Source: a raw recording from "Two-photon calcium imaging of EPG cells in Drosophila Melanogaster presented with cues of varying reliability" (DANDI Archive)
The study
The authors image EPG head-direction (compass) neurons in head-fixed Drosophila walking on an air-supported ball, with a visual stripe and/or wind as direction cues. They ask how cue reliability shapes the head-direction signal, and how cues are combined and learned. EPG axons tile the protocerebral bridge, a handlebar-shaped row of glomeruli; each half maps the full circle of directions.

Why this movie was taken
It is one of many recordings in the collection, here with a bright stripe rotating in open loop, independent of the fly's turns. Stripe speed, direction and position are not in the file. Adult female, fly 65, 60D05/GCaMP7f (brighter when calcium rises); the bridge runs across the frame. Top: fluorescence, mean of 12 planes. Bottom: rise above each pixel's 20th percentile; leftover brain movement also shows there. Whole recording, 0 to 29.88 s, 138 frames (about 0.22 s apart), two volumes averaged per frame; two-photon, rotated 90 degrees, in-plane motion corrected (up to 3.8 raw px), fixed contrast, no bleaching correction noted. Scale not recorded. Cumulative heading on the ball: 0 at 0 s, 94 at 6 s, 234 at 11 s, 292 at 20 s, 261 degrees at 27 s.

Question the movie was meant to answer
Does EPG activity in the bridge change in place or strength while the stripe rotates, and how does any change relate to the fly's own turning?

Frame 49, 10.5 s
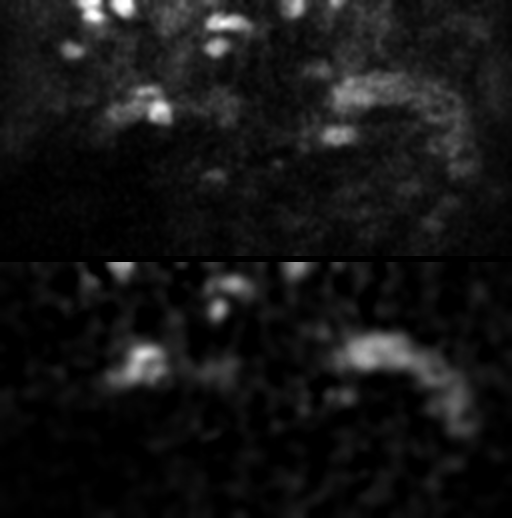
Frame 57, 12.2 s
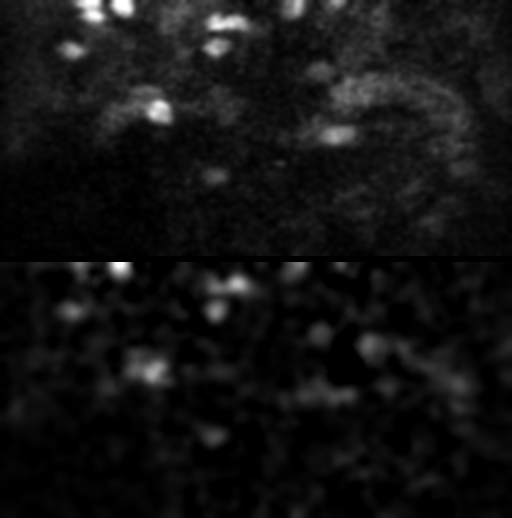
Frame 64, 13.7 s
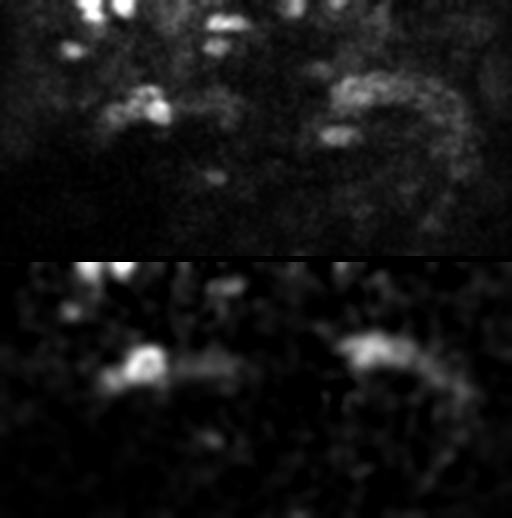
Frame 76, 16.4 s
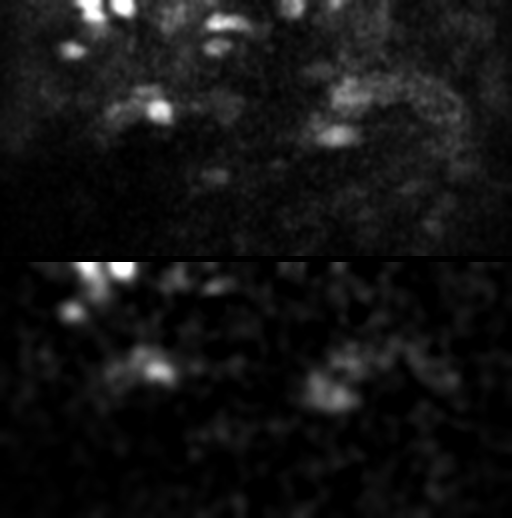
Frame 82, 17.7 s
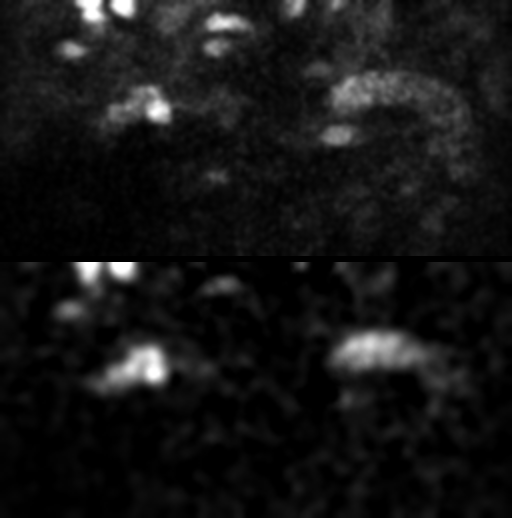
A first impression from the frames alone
EPG activity alternates between inner arch and innermost end about every 3.8 s without an obvious full sweep of the map. Seen in frames: strong paired peaks at 10.9, 14.4, 17.9, 21.2, 26.4 and 29.0 s, with mainly innermost activity at 12.6, 17.0, 20.7, 24.6 and 28.1 s. Established: an anchored compass following a rotating landmark should circle the map once per rotation. Here most cycles look like a back-and-forth between neighbouring headings plus a change of strength. Inference: the visual drive may capture the peak over only part of each rotation, for example while the stripe is visible on the display or where the ring-neuron map is strong, and let it relax otherwise. Part of the sweep could be hidden because the far outer part of the opposite half is nearly dark. The notes record the rhythm; how the peak returns is the unexplained part.

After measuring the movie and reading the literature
Fly compass often fails to circle with stripe
While a bright stripe circled a fly, activity in its compass neurons alternated between two distant parts of the map about every 3.8 seconds, and in none of 7 cycles did the measured position advance by three quarters of a turn or more.

If a circling landmark controls the fly's compass, one peak of activity should travel round the map on each turn. Stripe position is missing from this file, so the decisive comparison with stripe angle could not be made, and the cause of what follows is untested.

Seen: the inner arch of the bridge and its partner patch rise together (r = 0.91), in antiphase with the innermost end (r = -0.83), every 3.8 s. In-plane motion and duplicated frames do not explain it; stray light is at most faint, and depth movement was not measured. The rhythm probably comes from the stripe. Two other open-loop movies share it, two have 1.9 s, and the one closed-loop movie has neither. The protocol includes 90 and 180 deg/s, within about 5%.

Does the peak go all the way round? Not consistently. In 0 of 7 cycles does the phase advance three quarters of a turn; in 4 of 7 it moves by about a third or less, and 3 are intermediate. The wave is mostly standing (index 0.29). I added an artificial rotation of equal strength to this movie's own residual activity: an index as low never occurred in 300 runs of any of four variants, and a route difference as small in at most 0.3%. So steady rotation hidden by noise or dim glomeruli is unlikely.

A plain swing is not proven either. Of 17 neighbouring transitions 6 use the same side, 3 opposite sides and 8 cannot be called; the 3 opposite pairs share one direction, and 21.6-22.2 s looks like a sweep. Two sites trading strength without movement fits about as well. The sites are roughly 120 deg apart, not neighbours, and the listed 21.2 s peak is off rhythm.

Other flies give mixed results. Fly 68 winds in 4 of 7 cycles, twice each way; flies 64 and 63, at 1.9 s, wind in 6 and 8 of 15, with significant route differences. Non-winding cycles thus occur at both rhythms, and no speed effect is claimed. The phase estimate is least reliable when activity is weak.

The best reading is incomplete capture of the map by the stripe. Competition with self-motion is a reasonable cause, but the slow drift follows turning with opposite signs in the fly's two movies, so it is not shown here. A display gap is unlikely, since the panorama was 360 deg.

PMC9729112 already reports that the bump often fails to track an imposed rotation, and the source plots this condition in Extended Data Fig. 7 (bottom), which I could not see. What may be new is only the two-site form, in one fly.

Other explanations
(1) Full rotation in every cycle, hidden by dim glomeruli or noise: 0.1; rotation in a minority of cycles: quite possible. Against the first: the sensitivity test, up to 0.3% of runs as low as observed, and simulated dimming to 5-10% still gives index 0.95-0.98. For rotation at times: all 3 opposite-side pairs here and 5 of 5 in the second movie go the same way; outer limb lights near 10, 17.5 and 22-23 s.
(2) Stationary alternation: two sites trade strength without movement, 0.35. Common route score 0.05 in 9-30 s is nearer simulated alternation (0.06) than swing (1.38). In fly 68 the intermediate site shows a strong second harmonic (30.0 v. 5.2), which favours passage there, but that is another fly.
(3) Display gap 0.05: panorama 360 deg, one top-row panel missing. The rear blind zone, 150-210 deg excluded by Fisher et al., remains open.
(4) Smooth speed-limited tracking with phase slips 0.1: simulated index 0.99-1.0 at K/omega >=0.5, but 0.34 at K/omega 0.3, near the observed 0.29; that weak pull should give only a small wobble (inference), against about 153 deg seen.
(5) Motion, light leak, fly's rhythmic turning: 0.05. Shifts correlate at most |0.16|; heading has no 0.26-Hz peak (sampled at 1 Hz). Against: one background ROI has a faint peak at 0.261 Hz (sd 0.5 raw units, r -0.30); movement in depth was not measured.

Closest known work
PMC9729112 (opened), the nearest: EPG imaging with jGCaMP7f and a bar rotated in open loop at about 18 deg/s. Same: 'Often, however, the bump did not track the cue accurately', attributed to conflict with self-motion. Differs: ellipsoid body, five times slower, scored by mutual information. Left as new: only the description, in one movie, of alternation between two distant sites with little net turn.
PMC12321575 (opened): same data; see above.
PMC5440168 (opened): passages found use closed-loop stripe or darkness.
PMC12724720 (opened): stepped optogenetic pairing and closed loop; no constant open-loop rotation in the passages found.
PMC11446847, PMC11349202, PMC5306390: search hits only, not opened. Two classic papers searched by title were not found.

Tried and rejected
Phase from the right limb jumps where amplitude is near zero, so two further measures and a sensitivity test were used; the phase-based counts in a check inherit this weakness. My earlier wording that flies 63 and 64 rotate fully, and that fly 68 clearly swings, was too strong: they wind in 8/15 and 6/15 cycles, and fly 68 winds in 4/7, two each way. In transition pairs fly 64 has 20 opposite, 6 same, 3 unclear; fly 63 has 10 opposite, 0 same, 17 unclear; fly 68 has 5 opposite, 5 same, 4 unclear; the repeat of fly 65 has 5 opposite, 7 same, 4 unclear. The 5-22 s window in fly 68 was chosen after seeing it (route difference -1.02, p 0.03, n 8) and is descriptive. The left half of the main movie is too dim for its own phase. Fly 63's ball trace shows about -1,300 deg/s for 8 s and was not relied on. Averaging: in-plane residual motion, duplicated frames and stray light were checked. Averaging two volumes blurs about 21 deg of stripe travel per frame at this rhythm (40 deg at the faster), too little to turn a rotation into alternation; averaging 12 planes can mix overlapping neurites and depth movement, and this was not tested. The clip is the whole file, but half a stated 60-s block.

